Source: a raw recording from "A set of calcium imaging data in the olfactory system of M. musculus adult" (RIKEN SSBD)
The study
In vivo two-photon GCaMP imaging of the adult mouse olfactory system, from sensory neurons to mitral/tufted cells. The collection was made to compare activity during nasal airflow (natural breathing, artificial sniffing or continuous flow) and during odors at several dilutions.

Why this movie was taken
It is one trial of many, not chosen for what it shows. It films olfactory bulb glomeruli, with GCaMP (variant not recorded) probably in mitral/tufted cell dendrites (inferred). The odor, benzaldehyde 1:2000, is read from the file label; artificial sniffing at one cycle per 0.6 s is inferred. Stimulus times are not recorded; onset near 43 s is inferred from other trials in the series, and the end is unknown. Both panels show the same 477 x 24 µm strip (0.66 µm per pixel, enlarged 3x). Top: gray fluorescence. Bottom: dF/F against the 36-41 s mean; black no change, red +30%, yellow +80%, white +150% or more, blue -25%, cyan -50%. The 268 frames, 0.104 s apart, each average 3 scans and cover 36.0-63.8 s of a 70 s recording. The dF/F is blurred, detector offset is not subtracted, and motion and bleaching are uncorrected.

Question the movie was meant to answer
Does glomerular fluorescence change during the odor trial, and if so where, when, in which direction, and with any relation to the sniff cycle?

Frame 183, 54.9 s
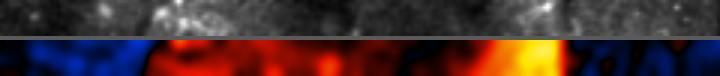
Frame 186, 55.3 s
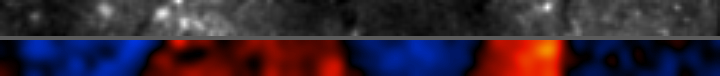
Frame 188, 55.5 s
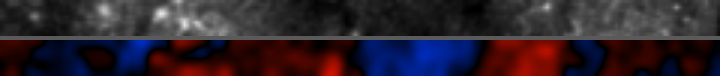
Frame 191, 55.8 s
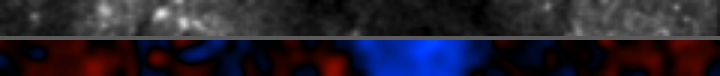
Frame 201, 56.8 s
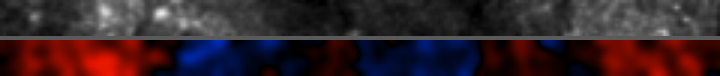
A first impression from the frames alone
Activity reverses at presumed odor offset: middle glomerulus undershoots as both flanks overshoot. As the second glomerulus falls from its last peak (54.9 s) to rest by 55.8 s, the middle misses its 55.5 s pulse and sinks to nearly 20% below rest, about twice its usual trough. Both suppressed flanks lift past rest within 0.1-0.3 s. The middle then recovers over about 3 s while still pulsing. The middle was almost unaffected by odor after its first two sniffs, so a large offset dip there is not a simple loss of odor drive. It may have been held near its ordinary level by balanced excitation and inhibition, with excitation ending first. The dip would then reveal inhibition that the steady odor period hid.

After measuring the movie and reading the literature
One glomerulus dips as neighbours rebound at odor end
When one odor trial ended, one smell-processing unit in a mouse's brain fell below its resting level while areas on both sides rose above theirs; the same unit also dipped, later and less, after an airflow-only trial, so a change in airflow may explain part of the dip, but the cause is untested.

The cause of this event could not be tested: there is one odor trial, one airflow trial of the same field, no blank and no flow record.

What is seen is clear. Benzaldehyde appears to act from about 43.3 to 55.3 s. At its end the middle glomerulus, near rest throughout steady odor (+0.5±0.8%), falls to a sniff-averaged -15%. All 18 of 18 blocks within it pass below every earlier cycle mean. One sniff pulse shrinks from about 17 to 4.6 and recovers over the next two sniffs. Both flanks, suppressed in odor, rise above rest: left to +13.6%, right to +12.1%, in 15 of 15 blocks each. They keep pulsing at the missed sniff, so ventilation had not stopped. The dip is deepest inside the glomerulus and weaker at its edges, unlike spill-over; shifts are at most 0.1 pixel.

The reader proposed that odor excitation and inhibition cancel in the middle glomerulus and excitation stops first. The airflow trial offers a simpler part-explanation. There the middle rises as much at onset (25.6 against 24.7), adapts near to rest, and ends below it at -10.3%. So such a sequence does not require odor, provided odor delivery changes flow, which is inferred. Weaker pulses afterwards, about 18 to 11, while the right flank's stay near 6, show that part of that fall is specific.

Several measurements go against airflow as the whole answer. Most of the strip declines after airflow: at 56.6-57.8 s G1 is at -5.4% and the left flank at -6.9%, against -9.6% in the middle, leaving only 4 to 6 specific points. The odor dip begins 0.8 s earlier, is deeper and shorter, and the two late middle traces do not correlate. With odor, the onset response also decays faster (0.56 against 2.06 s) and falls up to 14 points below airflow, as added inhibition would give. Against a needed balance, from 48.5 s the two trials differ by only about 4 points. I give airflow about 50%, the reader's balance about 20%.

The flanks cannot be explained by flow alone, since airflow excites them first and odor suppresses them. Rebound after suppression fits the inverted OFF responses of mouse mitral/tufted glomeruli in PMC13066794, as do G1 and G2 ending below rest. What is left as new is the middle dip, in one trial.

The source paper was not readable, so whether it plots this is unknown. Blank trials with the valve working, a flow trace and repeats would decide.

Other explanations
1. Balanced odor excitation and inhibition in the middle, excitation ending first (first reader). For: the onset response decays faster with odor (tau 0.56 against 2.06 s), up to 14 points below airflow at 44.7 s; the offset dip is deeper and coincides with odor clearance. Against: from 48.5 s the middle is within about 4 points of the airflow trial, so balance is not required; the middle departs one frame before the second glomerulus, though one frame in one event is weak. About 20%.

2. General OFF inversion of bulb output. In this odor trial G1, G2 and both flanks end on the opposite side of rest from their odor response (G1 -4.8%, G2 -12.4%, left +12.3%, right +7.1% at 60-63 s): 4 of 4 of these regions. The middle, nearly unchanged in steady odor, fits only if its first sniffs are what is inverted. About 20% for the middle; good for the flanks.

3. Flow only, no odor effect. Rejected for the flanks by their signs; the different middle shape also speaks against it.

4. Missed sniff or complete flow stop. Both flanks pulse at the missed cycle (13.1 and 7.8). Unlikely; a partial flow drop remains possible.

5. Spill-over from neighbours, motion, bleaching, display. Tested; under 5% for the odor dip, but a shared decline contributes to the airflow dip.

6. Suppression of sensory neurons by the odor, released at offset. Possible for the flanks; not testable here.

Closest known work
Nearest: PMC13066794 (opened by passages), 2026, mouse mitral/tufted glomerular dendrites with GCaMP6f, plus locust neurons. ON and OFF odor patterns are anticorrelated and persist for seconds; suppression after offset and rebound after suppression are discussed; release of inhibition is proposed. Same: flank rebound, G1 and G2 undershoot. Differs: awake mice, odor only, no airflow step in the passages read. Left as new: only the dip of a glomerulus that was near rest in steady odor and that also responds to airflow, in one trial.

PMC6397952 (opened by passages): mitral/tufted cells signal concentration steps, some decrements; flow equalized. Differs: spikes, concentration.

PMC3027679 (opened by passages): rat, airflow without odor drives respiration-related mitral/tufted activity. Differs: electrophysiology, no flow-off undershoot in the passages read.

PMC4219419 (opened by passages): no off responses in almost 1000 external tufted cell-odor pairs; occasional ones in mitral cells.

PMC6597857 (opened by passages): artificial inhalation, suppression by odor or clean air in some cells.

PMC3578271 (abstract only): juxtaglomerular neurons code odor offset.

PMC13116878 (abstract only): basal glomerular activity partly airflow-driven.

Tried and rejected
My first reading, that the airflow trial accounts for most of the middle dip, was weakened by a check: the early airflow fall is strip-wide and the specific part is 4-6 points. Complete sniff loss: flanks pulse on schedule. Spill-over: wrong spatial profile. Motion, duplicated frames, saturation: checks. Matching onset and offset decay as one adapting filter: odor gives 0.56 s on and 2.5 s off, and the airflow offset fit is unconstrained (16±26 s), so it is not supported. Gray-panel traces: same signs, display-dependent size. Literature searches returned no glomerular flow-off undershoot.

